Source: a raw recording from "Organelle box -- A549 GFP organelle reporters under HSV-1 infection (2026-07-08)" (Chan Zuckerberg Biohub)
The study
Live A549 human lung adenocarcinoma cells, each well carrying one GFP-tagged organelle marker, are left uninfected or infected with mCherry-tagged herpes simplex virus 1 (HSV-1) at MOI 3 and imaged every 3 h on a spinning-disk confocal.

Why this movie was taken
It is one of 32 infected fields (wells B3, C3) with this marker; 18 uninfected fields (A3, D3) are the controls. The collection was made systematically and this field was not chosen for what it shows. Four panels show one field: top left, GFP-TOMM70 (mitochondrial outer membrane); top right, label-free phase; bottom left, the virus's mCherry, which fills infected cells; bottom right, Hoechst (DNA). Seven frames, at 0, 3, 6, 9, 12, 15 and 18 h after virus addition; 0.351 µm per pixel. GFP is a maximum projection that may not span the whole cell depth; the other panels are one plane. Fluorescence is reduced in size, with gamma 0.7 and fixed contrast; the brightest parts can saturate. Bleaching, drift and focus are uncorrected. Cells can move, divide or detach unseen between frames. Fields of one well may overlap and are not independent replicates.

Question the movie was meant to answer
Over 18 h after HSV-1 is added, what, if anything, changes in the mitochondrial marker, cell shape, viral mCherry signal and nuclei, and when?

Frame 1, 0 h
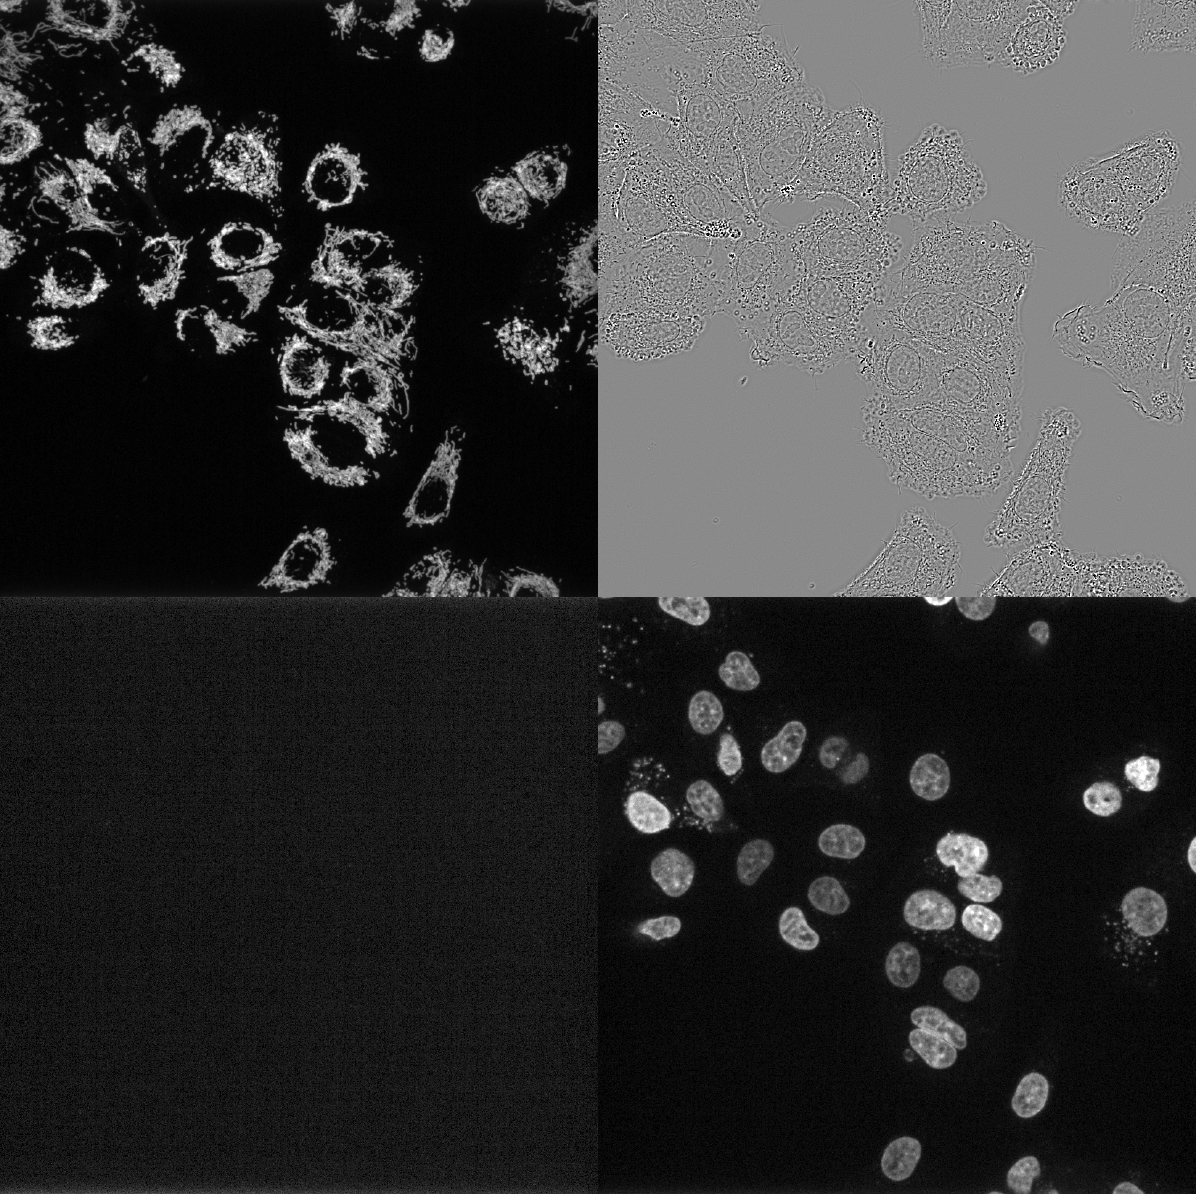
These A549 cells are flat, spread epithelial cells growing in islands with open substrate between them, and at 0 h they look like a pre-infection baseline. TOMM70 is an import receptor on the mitochondrial outer membrane, so its GFP tag outlines an organelle network that constantly fuses, divides and moves along microtubules. Here the network is concentrated around each nucleus and thins toward the cell edge. It already varies from cell to cell: some cells in the central island carry long tubules, while others hold short rods and dots, so fragmentation alone will not mark infection.

Nuclei are mostly smooth ovals with textured chromatin and dark areas that are probably nucleoli. A few are lobed or unusually bright, and some cells have Hoechst-positive specks in the cytoplasm, whose origin is unclear.

HSV-1 is known to deliver its genome to the nucleus, express genes in a cascade, and build replication compartments that push host chromatin aside. No mCherry rises above background yet, as expected before viral gene expression; this does not show whether virions have bound or entered. At MOI 3, random delivery predicts that about 95% of cells receive virus. The experiment asks when viral expression appears, and whether mitochondria, adhesion and nuclei change with it.

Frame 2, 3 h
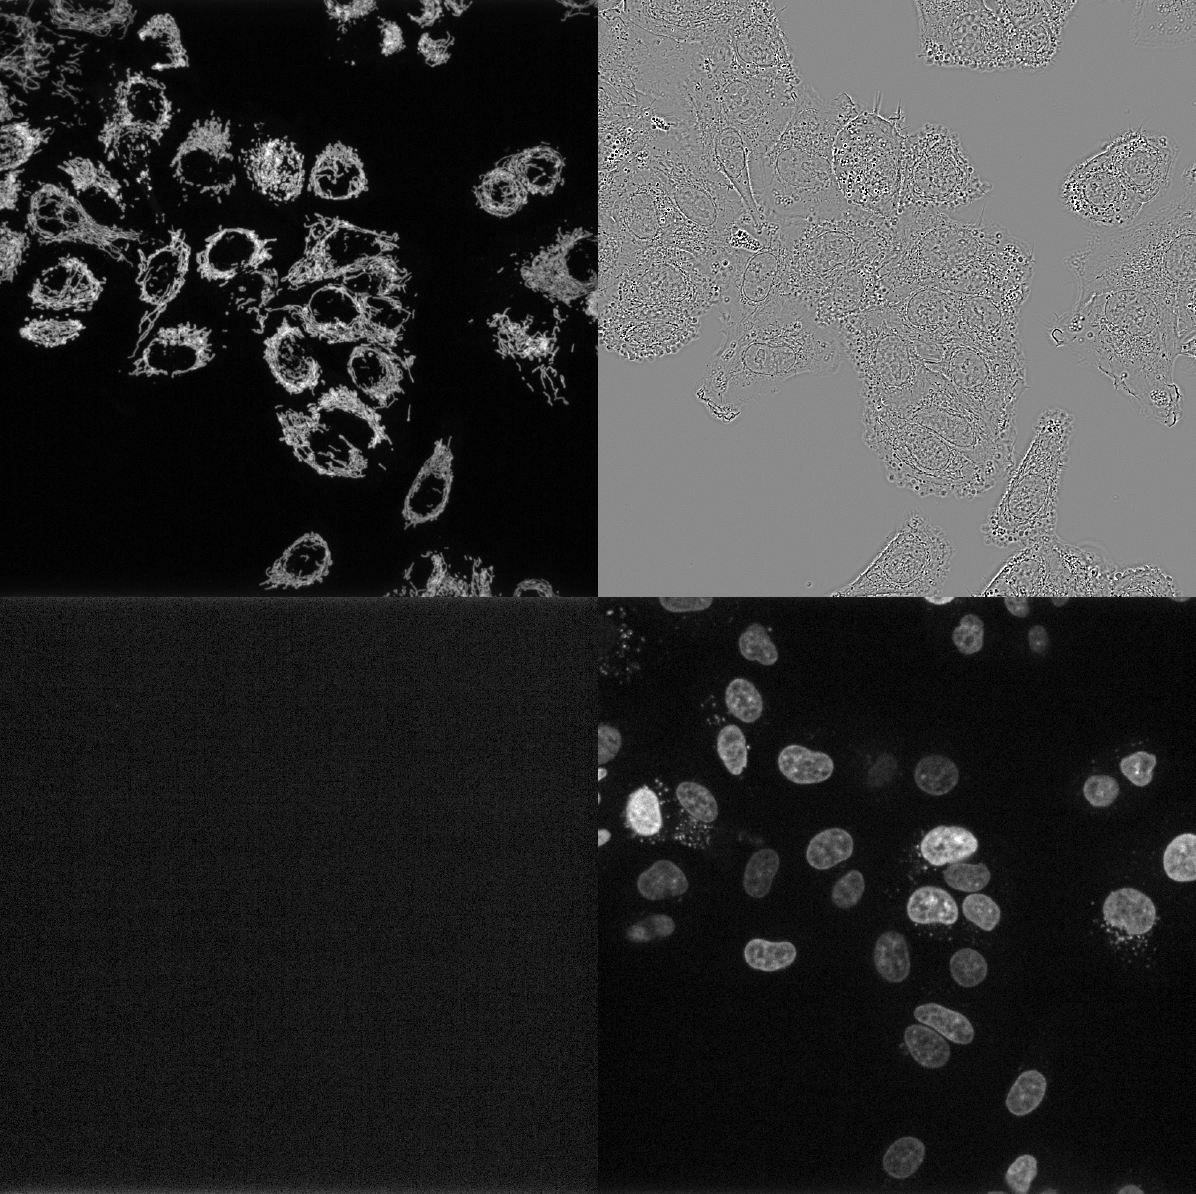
The mitochondrial networks have become more tubular in many cells over these 3 h. In the central island and the isolated cells below it, TOMM70 now outlines longer, more separate threads where many were short rods or clumps, and the density of free tubule ends falls by about a quarter, which suggests fusion has outpaced division. Two other virus-treated fields lengthen too, while three uninfected fields do not, so recovery from handling and sharper focus are poor explanations. An early effect of virus, or of its inoculum, is more likely; elongation by 4 h is reported in HSV-1-infected fibroblasts (PMC11045090).

One cell at the upper edge of the island differs: it keeps short, dotted mitochondria while its margin pulls in, leaving spiky retraction fibres. Its mitochondria were already fragmented at 0 h, so this is not clearly infection. Its faint nucleus may have left the imaged plane as the cell thickened.

Elsewhere cells stay spread, and one at the island's left edge extends a protrusion over open substrate. Nuclei keep textured chromatin, with no clear margination. mCherry is still at background, so viral expression, if begun, remains below detection.

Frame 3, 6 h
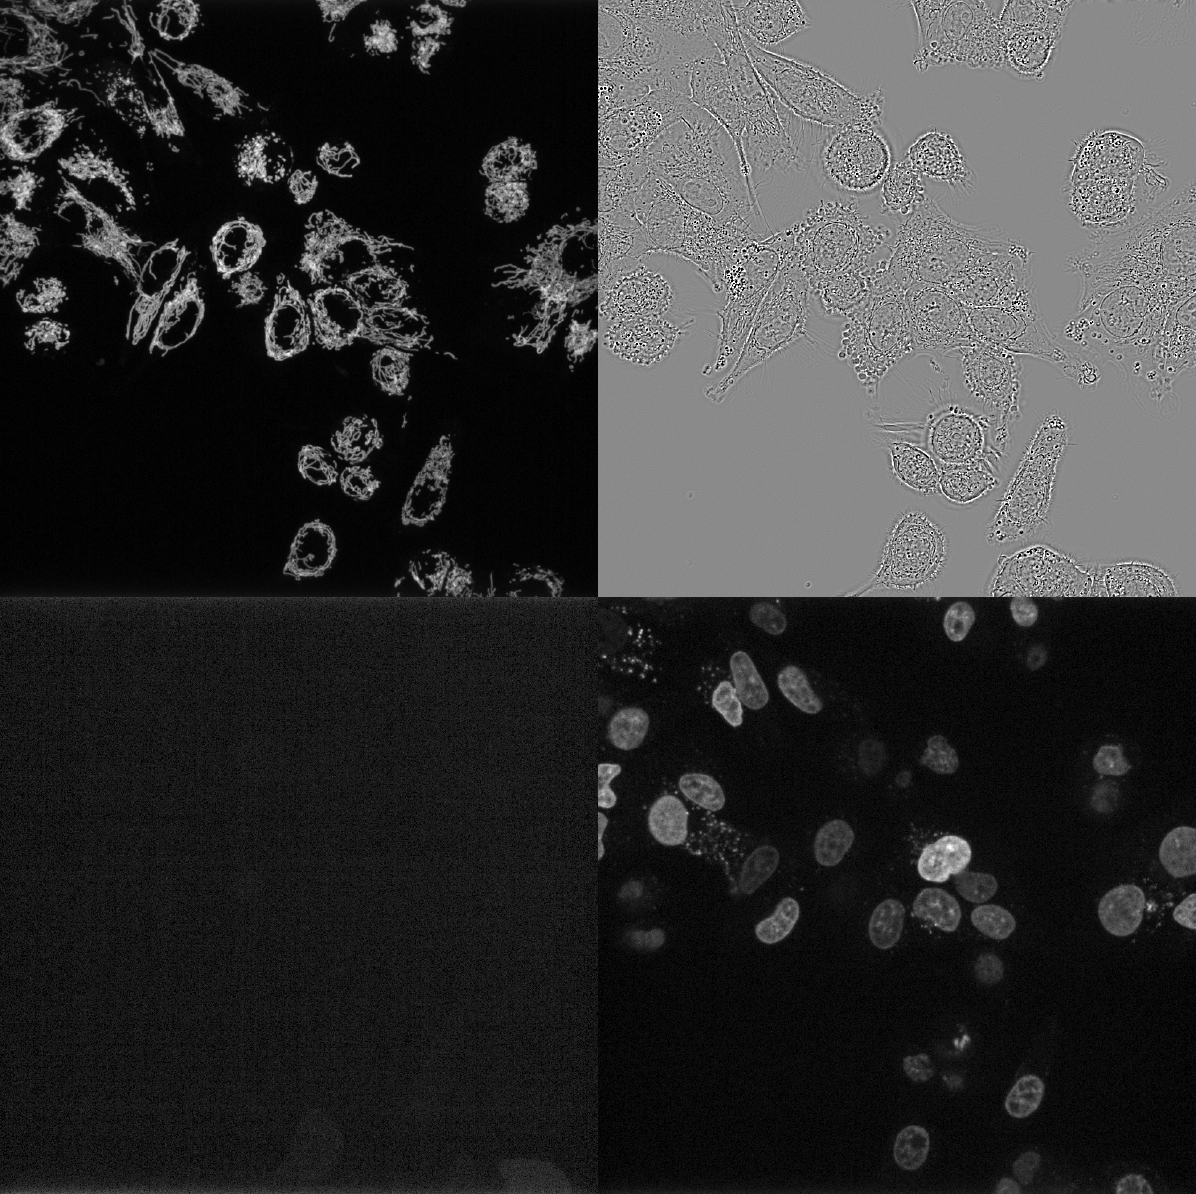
Viral gene expression is now detectable in a few cells, and many cells are losing their spread shape. mCherry rises faintly in the isolated cell below the island and in another at the field's lower edge, and barely in a small contracted cell at the island's centre. The isolated cell has rounded, leaving a trailing tail, yet keeps tubular TOMM70 threads around its nucleus, so expression can begin without fragmentation. Its nucleus shows larger dark gaps than at 3 h, possibly early replication compartments, though nucleoli could look similar.

Retraction extends well beyond cells with visible mCherry. Cell-covered area falls about 7% in this interval, and also falls in two other infected fields, while it rises in three uninfected ones, so retraction belongs to infection even before this reporter is visible. Cells left of the island have contracted, with shorter, clumped mitochondria, and the spiky cell is now spherical, supporting the idea that thickening dimmed its nucleus.

Some rounding is mitosis, which also rounds uninfected cells: two cells at the island's lower end are now three, one spherical with condensed chromatin. A cell at the upper edge has apparently become two unequal ones.

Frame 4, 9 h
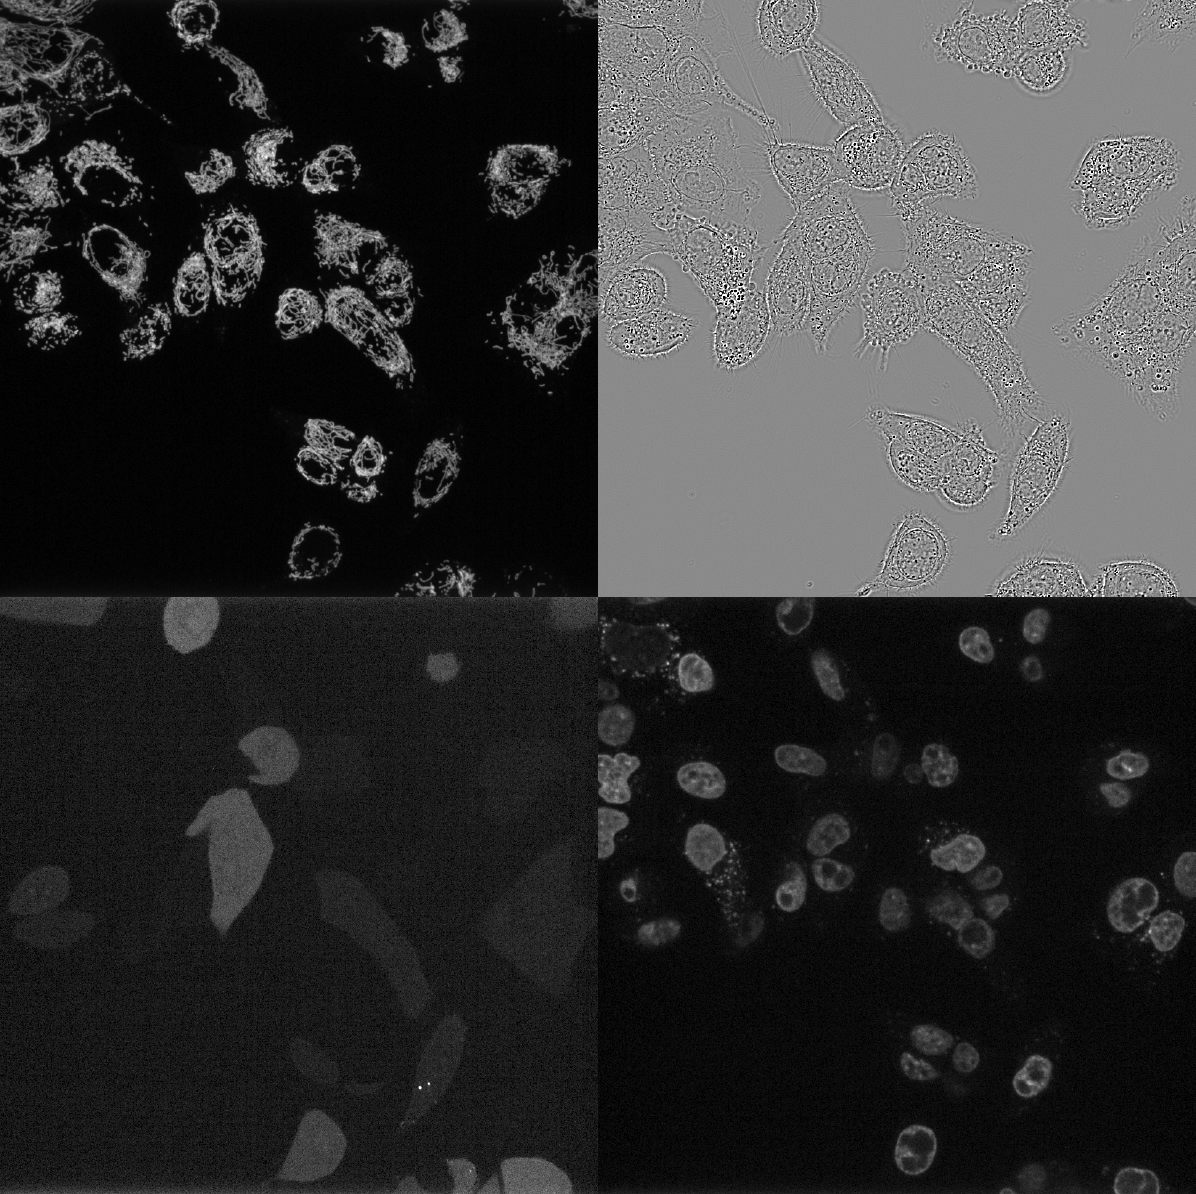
Viral gene expression has spread to many cells but remains unsynchronised: mCherry now fills roughly a third of the cell-covered area, strong in a few cells and faint in others. Onset spreads of more than 3 h are reported even in deliberately synchronised infections at similar MOI (PMC5671993).

The main new event is probable cell fusion. In the central island, two cells that had separate outlines and networks at 6 h, only one faintly positive, now share one outline, one TOMM70 network and even mCherry around both nuclei. A pre-existing binucleate cell cannot explain this, though close overlap remains possible. The elongated cell nearby also now holds two nuclei.

Nuclear remodelling is now convincing. The isolated cell below the island has chromatin pressed into a rim around a largely dark interior, consistent with growing replication compartments. A large right-hand nucleus, even-textured at 6 h, now has broad dark lobes despite faint mCherry.

In that isolated cell, TOMM70 has thinned to a sparse ring of shorter pieces; elsewhere mCherry-positive cells still hold tubules. The lower trio has spread again and now has four nuclei and four networks, supporting mitosis.

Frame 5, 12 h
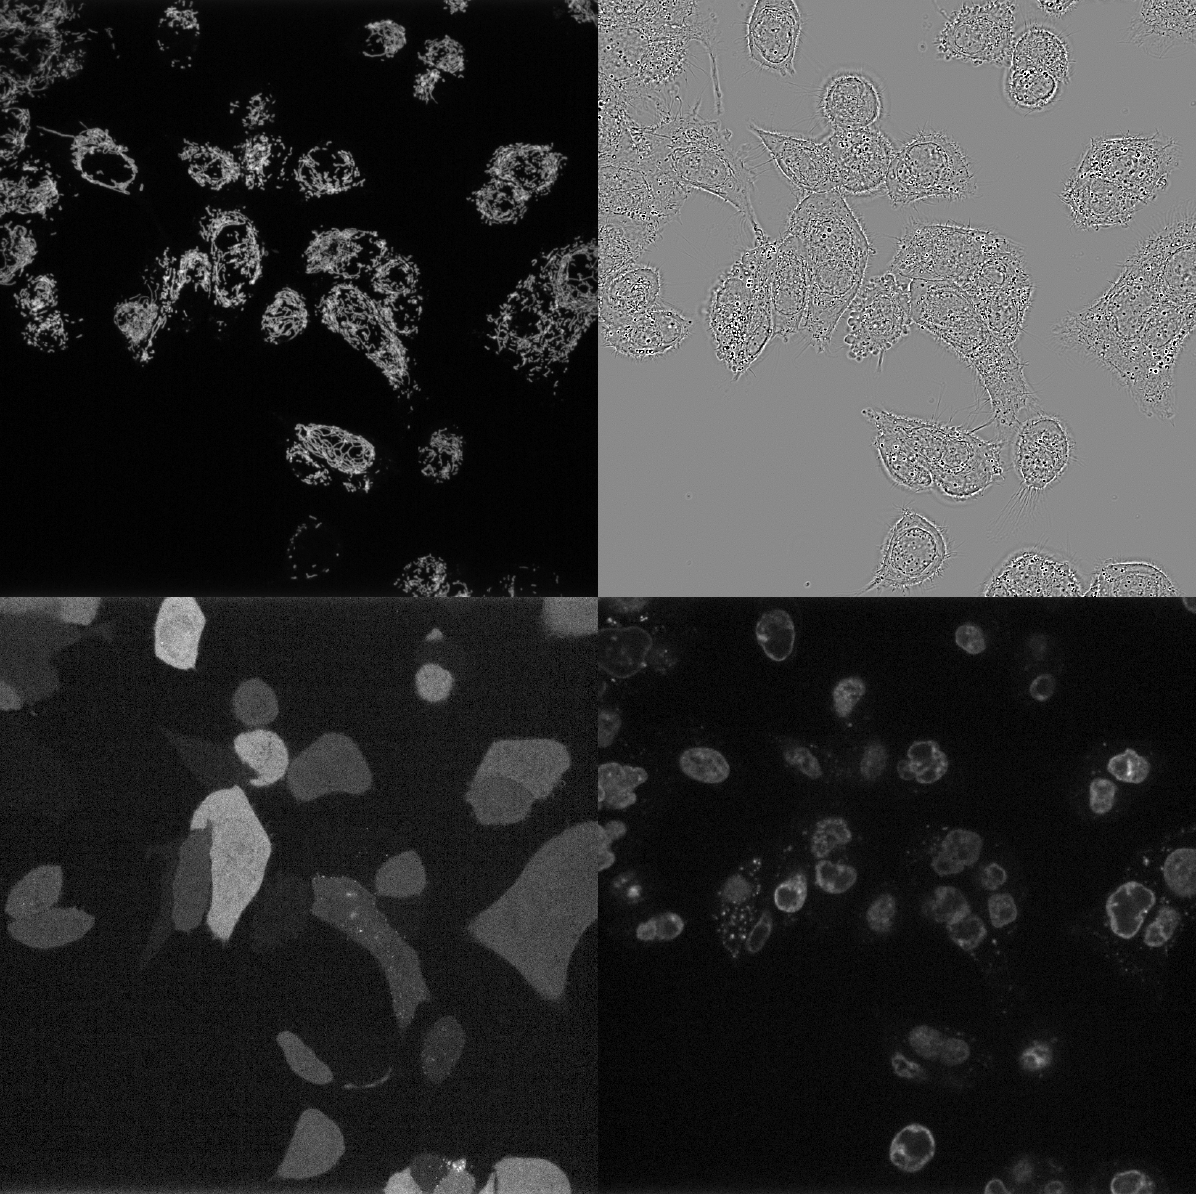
Most cells are now expressing viral genes. mCherry has brightened in the early cells and appeared in many neighbours, including a beaded-edged cell at the island's centre that is only just positive. Many adjoining cells keep sharply different levels, so their cytoplasms remain separate, but the central bright cell still has equal mCherry around both nuclei. The large right-hand outline now also includes a third nucleus whose surroundings were near background at 9 h, so fusion looks probable in a minority of cells.

The earliest expressers show much less TOMM70. In the isolated cell below the island it is reduced to a few scattered short rods, and the strongly expressing cell at the upper edge has gone from a dense ring to sparse fragments. Both remain attached, and bleaching alone would not spare their neighbours. Fission with loss of marker could explain this, but so could mitochondria lying outside the imaged depth in a rounding cell. The bright central cell keeps a denser network, so mCherry level alone does not predict the change.

Chromatin margination has advanced: the large right-hand nucleus is now a scalloped rim. In the lower group, an mCherry-negative outline keeps long tubules around two even-textured nuclei, probably sister nuclei from the 6 h mitosis, either unseparated or tightly apposed.

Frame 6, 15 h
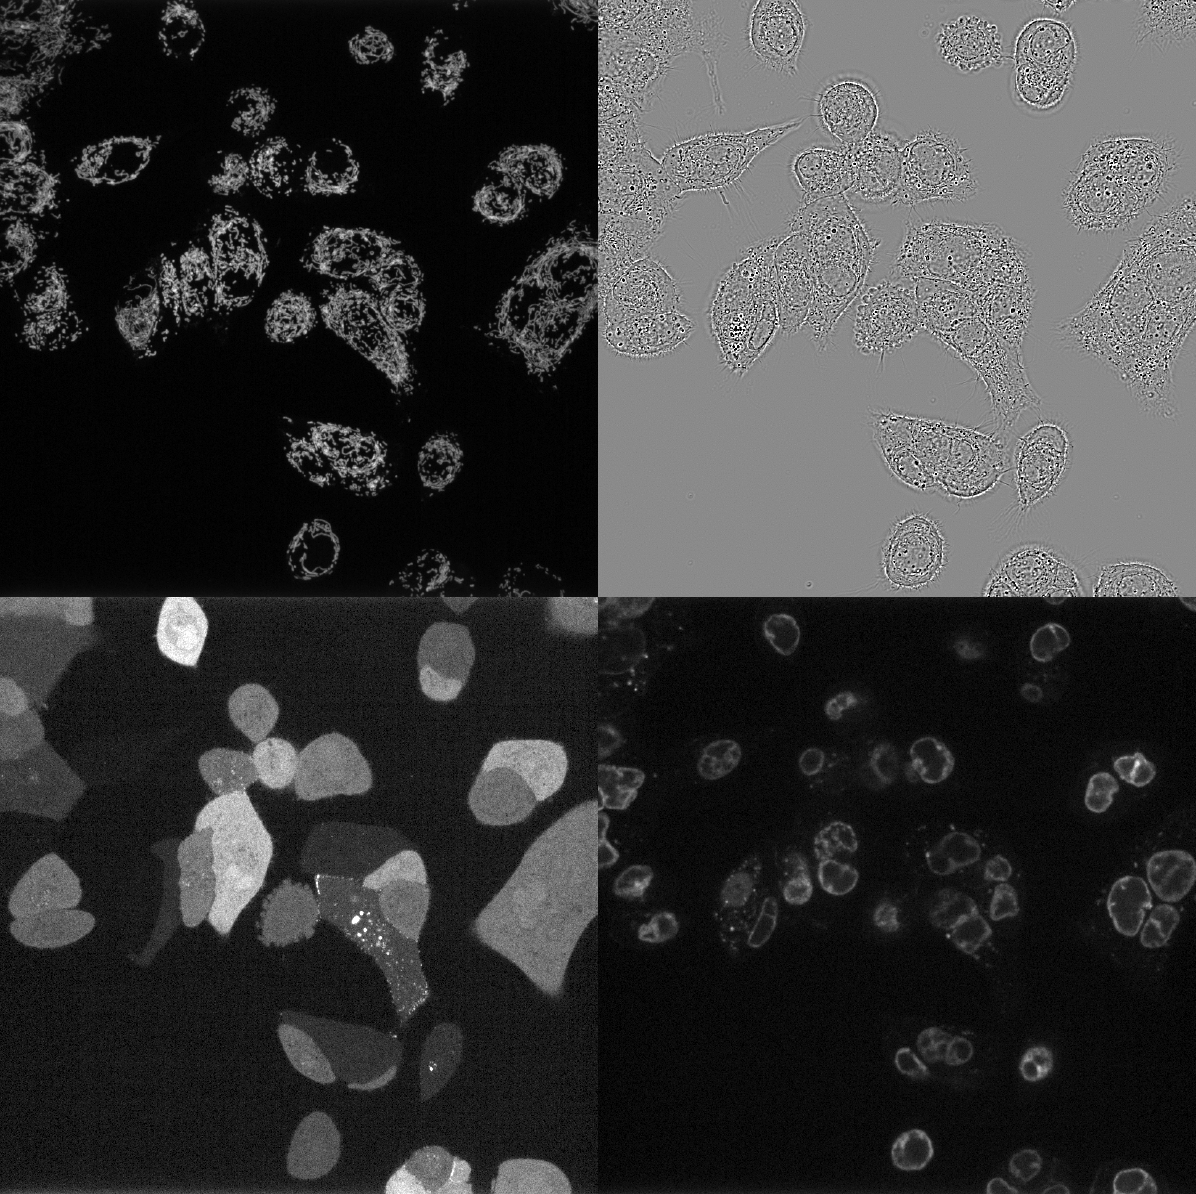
Viral expression has reached nearly every cell, including late starters, and margination is now widespread: nuclei with a rim clearly brighter than the centre rise from about a fifth to over two fifths of those measured. In the lower group, the binucleate-looking cell that was mCherry-negative at 12 h is now faintly positive. Its long TOMM70 tubules have broken into shorter pieces, and round dark areas have opened in its nuclei, probably replication compartments. These changes within one 3 h interval are the clearest link here between infection and fragmentation.

The isolated early expresser again shows a fairly continuous TOMM70 ring around its nucleus, and the upper-edge cell has partly recovered too. Their sparse networks at 12 h were therefore probably out of the imaged depth, so marker destruction is doubtful.

An elongated central cell with modest diffuse mCherry has gone from a handful of puncta to dozens, in its cytoplasm and along its margin. Assembling virus, protein aggregates or endolysosomal cargo could explain them; the tagged protein is unspecified. Its left neighbour, barely positive at 12 h, has brightened steeply. That cell's beaded margin predates its expression, and similar margins occur in uninfected cells, so it does not show cortical damage. The upper-right pair keeps a sharp mCherry boundary within one rounded outline, arguing against fusion there.

